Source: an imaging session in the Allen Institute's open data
# The visual cortex of a mouse that sat out its task

This mouse was supposed to lick for water whenever a flashing picture changed. She did so for 2 of 345 changes. She spent most of the hour motionless, and as she sat, the neurons of her primary visual cortex came to rise and fall together in slow waves, as they do in a drowsy animal.

One might expect such a cortex to stop following the screen. It did not. Its neurons identified the picture on more than 99% of flashes, and marked a change more distinctly at rest than during movement. Rest did alter other things. It weakened the upper layers' response to repeated pictures and shifted the cells' preferences. It also tripled the rise in activity that many cells showed when a flash was left out.

## The circuit and the experiment

Primary visual cortex receives the eye's signals through the thalamus, mainly in layer 4. Layer 4 drives layers 2 and 3, which pass the result to other cortical areas. Above them lies layer 1, a mat of dendrites and long-range axons whose few resident neurons are inhibitory. Arousal systems that release acetylcholine and noradrenaline act on all these layers.

The mouse, a four-month-old female, expressed the calcium indicator jGCaMP8s in the cell bodies of excitatory and inhibitory neurons alike. A two-photon microscope followed 2,494 neurons in a column 400 µm wide, at eight depths from 40 to 327 µm, about 9.5 times a second. The top plane lies in layer 1, and the bottom one probably near the border of layer 4. Activity is given as the percentage change in a cell's fluorescence (ΔF/F). Overlapping cells in different planes showed no sign of being the same neuron counted twice.

One of eight natural photographs flashed for a quarter of a second every 0.75 s. It repeated about a dozen times and then changed to another. On 180 occasions a flash was omitted and the screen stayed grey. At this stage of the protocol the pictures belong to a second set, introduced after training, which should no longer be entirely new. Responses reached half their peak about 60–100 ms after flash onset at every depth.

Only 13 licks were registered in the hour, so the session says nothing about decisions. The mouse's wheel, however, defines three conditions independently of the neurons. **Movement**, slow walking and shuffling at about 4–5 cm/s, filled 13% of the hour. **Short rest**, 3–30 s after the last movement, filled 31%. **Long rest**, more than a minute after it, filled 29%. No pupil measurements or brain waves were available, so drowsiness is an interpretation.

## 1. The column falls into step over a minute of stillness

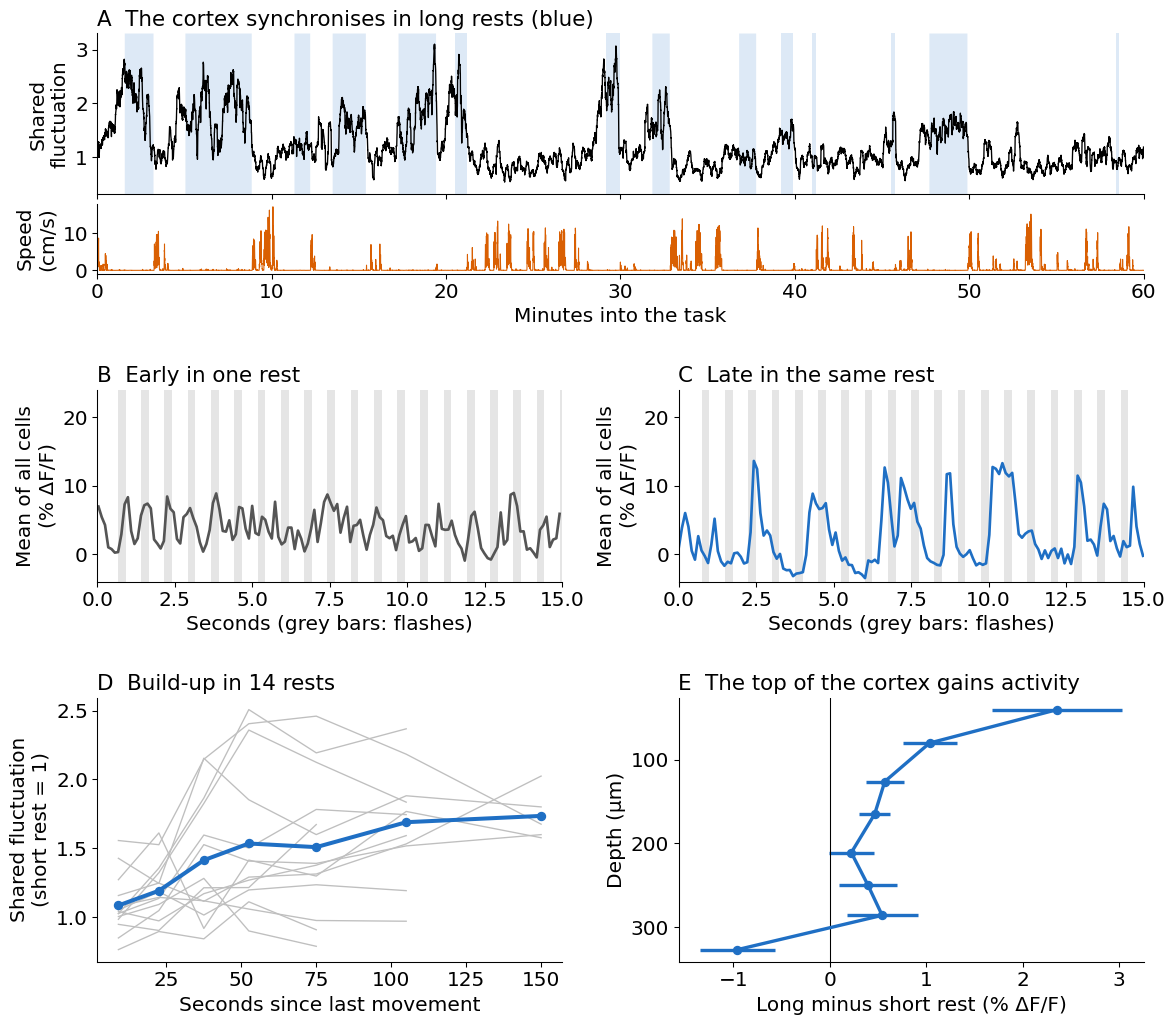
Early in a rest, the population answered most flashes with a small, regular pulse (panel B). Later it could alternate between bursts and lulls lasting a second or more, with some flashes barely lifting the average (C, one of the strongest examples). The shared fluctuation, meaning the swing of the population average after the usual picture response is removed, was 1.7 times larger in long rest than in short rest. Chance alignments with the wheel never gave more than 1.2. The average correlation between two cells rose from 0.014 in movement to 0.021 in short rest and 0.058 in long rest.

The state came on slowly and ended fast. It built up mostly between 20 and 60 s after the last movement (D), and was gone within about five seconds of the next one. It grew in 12 of the 14 rests long enough to test, and it appeared in both halves of the session, though more strongly in the first (A). Fully subtracting the glow of the surrounding tissue, the neuropil, halved the correlations but left their proportional rise intact.

Other work shows that cholinergic and noradrenergic axons in cortex follow arousal, and that cholinergic activity is sustained during locomotion (Reimer and colleagues, 2016). A gradual loss of this drive would let the local network lapse into collective bursts and pauses. That is the probable mechanism, although neither transmitter was measured here.

## 2. Layer 1 is active in both movement and long rest

Long rest did not quieten the upper cortex. Activity rose most at the very top (panel E above). The 43 layer 1 neurons averaged 6.3% ΔF/F during movement, fell to 3.1% in short rest, and climbed back to 5.5% in long rest. As a group they gained activity in 13 of the 14 long rests. Fifteen of them rose reliably, and none fell. Ten of those fifteen were also excited by movement, so the same neuron could be busy in both extreme states.

The share of cells that gained activity shrank with depth, from 35% at 40 µm to 18% at 80 µm and about 5% at 211–286 µm. Full neuropil subtraction left 23%, 7% and 5%. The deepest plane tended to lose activity, though that evidence is weaker. Slow changes in blood flow can alter brightness, but the layer 1 cells also gained in brief calcium events, which such changes would not readily mimic.

Acetylcholine is known to excite layer 1 interneurons (Alitto and Dan, 2013), which could explain the peak during movement. Inhibitory subtypes also differ in whether they prefer running or synchronised rest (Bugeon and colleagues, 2022). My guess is that some layer 1 cells have two sources of drive: arousal inputs when the mouse moves, and the bursts of the network beneath them when she is drowsy. Short rest supplies neither. A lingering suppression after each movement could also produce the dip.

## 3. Picture identity survives the slow waves

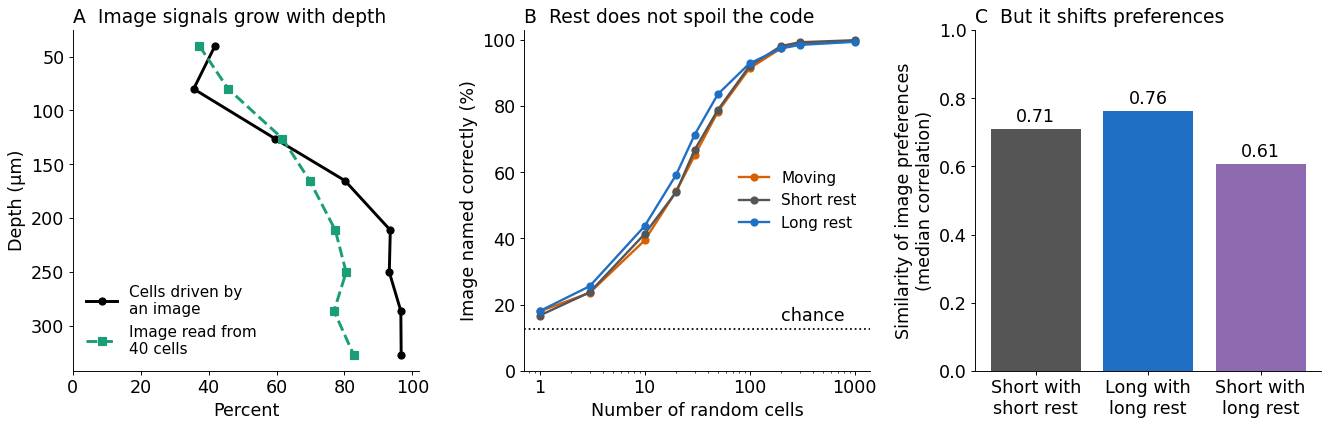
At least one picture reliably excited 83% of the neurons, and the typical responsive cell answered three of the eight. Depth mattered greatly (A). Only 37% of cells at 40–80 µm were driven, against 97% at 286–327 µm. Full subtraction of the neuropil lowered these figures to 29% and 91% and left the gradient intact. The likely reason is that deeper cells sit closer to the thalamic input while the top planes hold a larger share of interneurons, though crowded deep cells may also pick up their neighbours' light.

Few cells were needed to tell which picture was on the screen. On single flashes held out from training, where chance is 12.5%, ten random neurons gave the right answer 42% of the time. Fifty gave 80%, a hundred 92% and two hundred 98%. The whole population made five errors in 4,621 flashes. Information was unevenly spread: ten neurons chosen for their selectivity reached 97%.

Long rest cost almost nothing on average (B). Fifty cells scored 78% in movement, 79% in short rest and 84% in long rest. That apparent advantage was not consistent from one rest to the next. The whole population still scored 99.6% in long rest, so the eye must have gone on receiving the pictures.

The lulls did have a local cost. On the tenth of long-rest flashes with the least population activity, fifty cells scored only 54%, against 88% on the tenth with the most. Yet even in those lulls the whole population scored 97%. The waves probably push many cells up and down together, while picture identity lies in which cells are more active than others. A downstream neuron that compared enough inputs could largely ignore them.

## 4. Preferences shift with state but barely with time

Among the 1,986 neurons that were both driven and selective, the profile of responses to the eight pictures changed little over the hour. The median correlation between the first and second half was 0.90. Interleaved samples, which differ by noise but not by elapsed time, gave 0.92. The favourite picture stayed the same in 73% of these cells, against 77% for interleaved samples, and in 94% of the 391 strongest responders.

A minute of stillness had a clearer effect (panel C above). With smaller, equal samples drawn from separate rests, a cell's profile correlated at 0.71 between short rests and 0.76 between long rests, but at only 0.61 across the two conditions. The average response to the favourite picture held steady, at 14.2% in short rest and 14.5% in long rest, but individual cells did not. Among the strongest fifth of responders, it rose reliably in 8% and fell in 12%. The response to the other seven pictures slipped from 2.6% to 2.0%, mainly because activity between flashes rose.

Because separate long rests resembled each other, the circuit seems to return to much the same altered code each time. Falling arousal may reweight each cell's inputs. There is a plainer rival that this session cannot exclude: a smaller pupil, a drooping eyelid or a shift of gaze would change the image on the retina.

## 5. The cortex marks changes that the mouse ignores

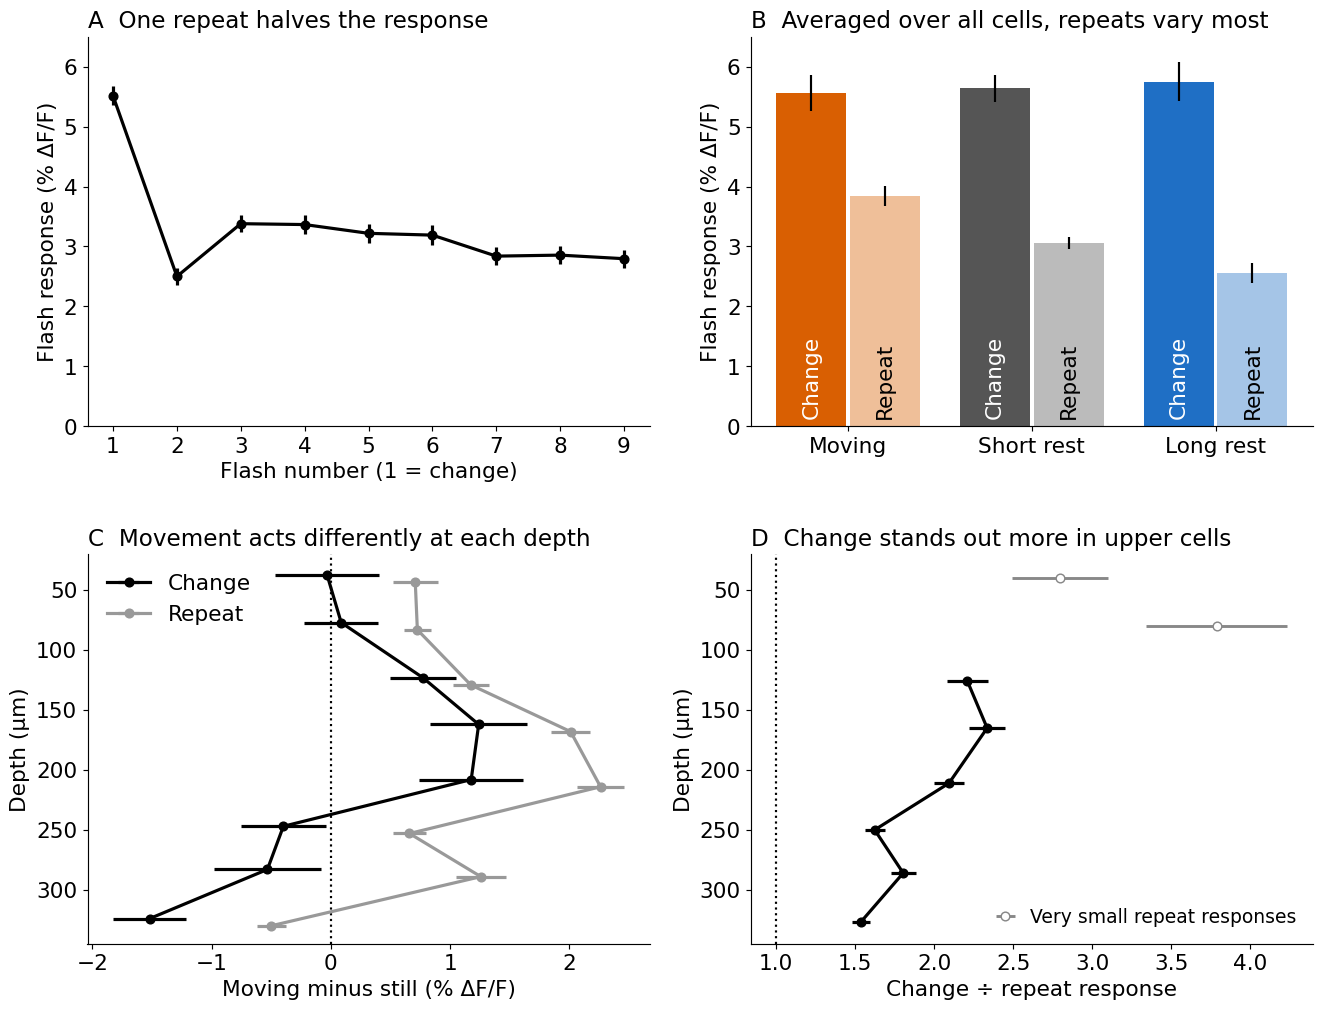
A changed picture raised the average cell's activity by 5.5% ΔF/F, against 2.9% for a well-repeated one (the fifth flash or later). The drop was essentially complete by the second flash (A). In all, 41% of neurons responded reliably more to a change (27% after full neuropil subtraction), and fewer than 1% reliably less. The mouse showed little sign of noticing. She began moving after 4.6% of the changes that found her still, and after 3.8% of repeats.

Averaged over the column, the response to a change was about 5.6% in all three conditions, while repeats fell from 3.9% in movement to 3.0% in short rest and 2.6% in long rest (B). A change therefore stood out by a factor of 1.5 in movement, 1.8 in short rest and 2.2 in long rest. Only the first step reflects less activity during repeats. The second comes from more background activity between flashes.

The steady average hides opposite effects at different depths (C). At 126–211 µm, movement raised the change response from 4.9% to 5.9% and nearly doubled the repeat response. At 327 µm it lowered the change response from 5.3% to 3.8%, although brief calcium events did not show this fall.

Detecting a change took more cells than naming a picture. A hundred random neurons distinguished a change from the preceding repeat on 75% of flashes, where chance is 50%. The whole population reached 93% at rest and 78% in movement, and rest kept its advantage with equal numbers of examples.

Change also stood out more toward the surface (D), by a factor of 1.7 at 286–327 µm and 2.3 at 126–165 µm. The still larger ratios in the top two planes rest on very small repeat responses and are unreliable.

Adaptation is the probable mechanism. Synapses carrying the repeated picture would weaken, while a new picture arrives through fresher ones. Hu and colleagues (2021) argued that such adaptation provides the short-term memory this task needs. Depression accumulating over successive synapses would fit the depth gradient. Here a strong change signal needed no participation in the task. The mouse's failure to lick cannot be blamed on a lack of information in this piece of cortex.

## 6. A missing flash releases activity mainly when the mouse is still

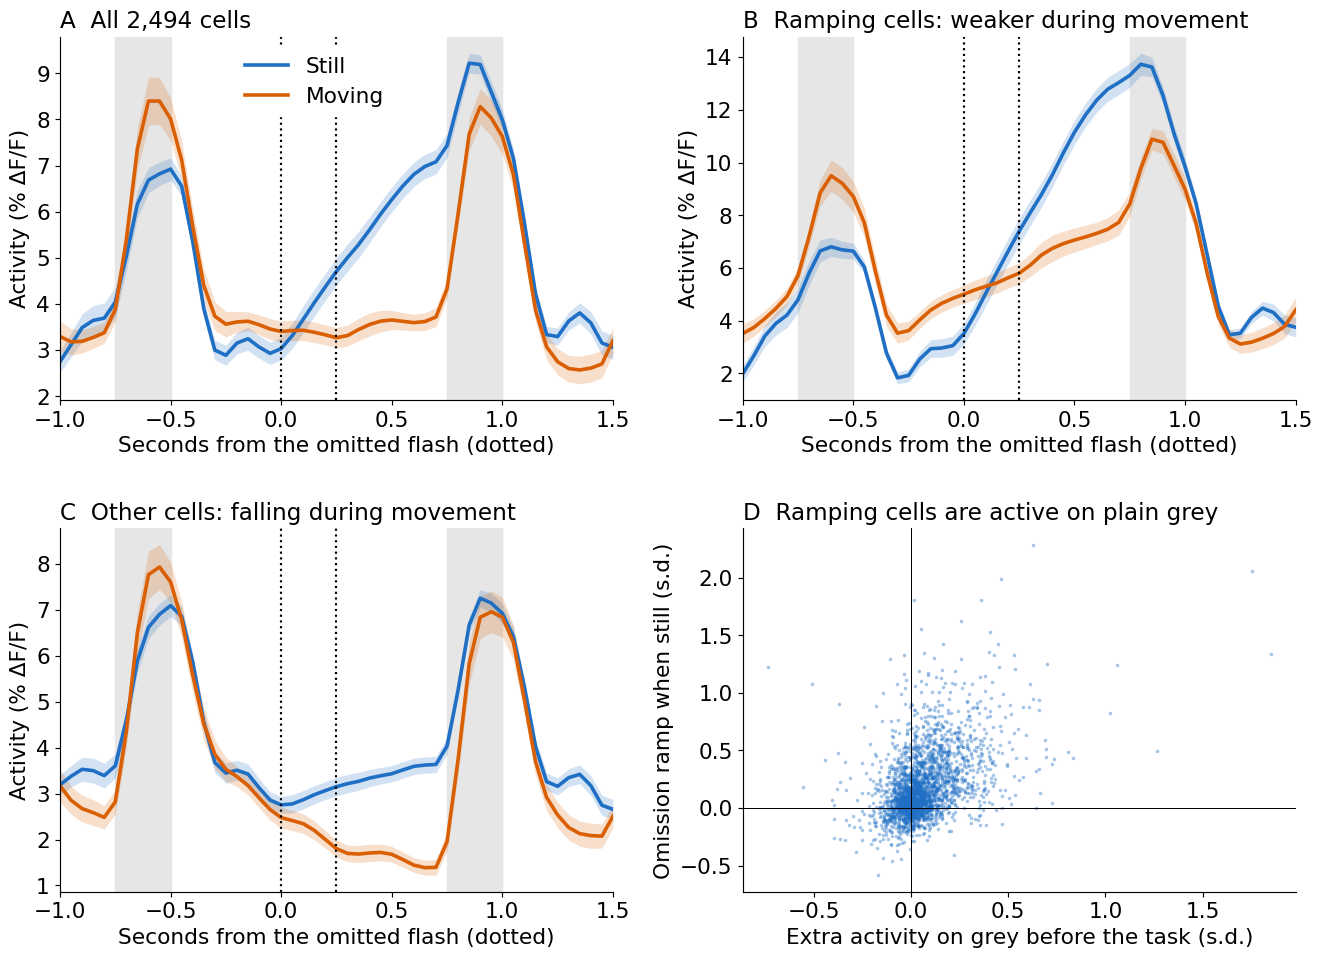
When a flash was omitted, 36% of neurons became reliably more active over the following 0.75 s. The same comparison on ordinary flashes picked out 0.5%, and full neuropil subtraction still left 27%. The ramp was common in layer 1 (47% of cells), scarce at 126 µm (15%) and commonest in the deepest plane (58%).

Its size depended on stillness (A). Across 130 omissions at rest, the average cell gained 3.7 ± 0.3 percentage points (mean and standard error). Across 27 omissions during movement, it gained 0.1 ± 0.3. The resting omissions nearest in time to those 27 produced the full ramp, so slow drift does not explain the difference. Nor did the ramp need deep drowsiness, since it was about as large in short rest as in long rest.

Movement did not abolish the ramp, however. The ramping cells gained 9.6 points at rest and still gained 3.1 during movement (B), when the remaining cells lost 1.6 and cancelled them in the average (C). The 53 strongest ramping cells, scattered through all depths, gained 30 points at rest and 14 in movement, and their climb began before the flash was due. VIP interneurons, a class that inhibits other inhibitory cells, ramp in this way between familiar pictures and through omissions (Garrett and colleagues, 2020). Some of the 53 may be VIP cells, but the recording cannot identify them.

Is the widespread ramp a signal of violated expectation? Two observations favour something simpler. Ramping cells tended to be those that were active on a plain grey screen before the task began, when there was no rhythm to violate (D; rank correlation 0.43). And their activity during an omission bore little resemblance to their preference for the missing picture (median correlation 0.13). Each flash probably leaves a wake of suppression that holds down spontaneous firing, and an omission gives the resting network time to escape. Electrical recordings in this task likewise found ramps in visual cortex, with no distinct response at the moment of omission (Nitzan and Buzsáki, 2025).

A simple return to baseline is not the whole story. At rest the ramping cells reached 12% ΔF/F, twice their level on steady grey, and their climb steepened close to the time the flash was due. A rebound from inhibition could produce both features, but with only one flash rhythm it cannot be separated from a timed expectation.

## 7. Movement pushes individual cells both ways

Compared with short rest, movement raised overall activity in 33% of neurons and lowered it in 30%. Chance would give about 1% in total. Brain motion is a concern, because 9% of cells showed baseline shifts that might come from slipping in or out of focus. Without them the fractions were 31% and 28%. Counting only brief calcium events gave 29% and 15%, so the number of suppressed cells is the less certain figure.

Responses to the flashes themselves grew in 23% of neurons and shrank in 9%. Each cell's modulation was largely reproducible between the two halves of the session (rank correlation 0.69). The amplification belonged mostly to the upper layers. Flash responses were about 1.6 times larger during movement at 80–211 µm, only 1.1 times larger at 250–286 µm, and about a fifth smaller at 327 µm.

These opposing changes made movement easy to read from the population. Ten random cells distinguished it from short rest 78% of the time and fifty cells 92%, against a chance level of 50%, though brain motion may contribute. Cholinergic input is known to shift the balance among inhibitory cell types (Alitto and Dan, 2013). That could release some neurons while restraining others.

## What this column suggests

In this one session, a picture's identity and the fact that it had changed got through whether the mouse was walking or had been still for minutes. State altered even the strongest responses, but in different directions in different cells and depths, so that their average moved little. Responses to repeats and activity in the gaps shifted across much of the column.

My guess is that strong, unadapted input can drive this circuit under almost any waking condition, while arousal sets how much adapted input and spontaneous firing accompany it. The same mouse on a day when she works for her rewards would provide the test. If the guess is right, her repeat responses should grow proportionally more than her change responses, above all in the upper layers, and the omission ramp should shrink.

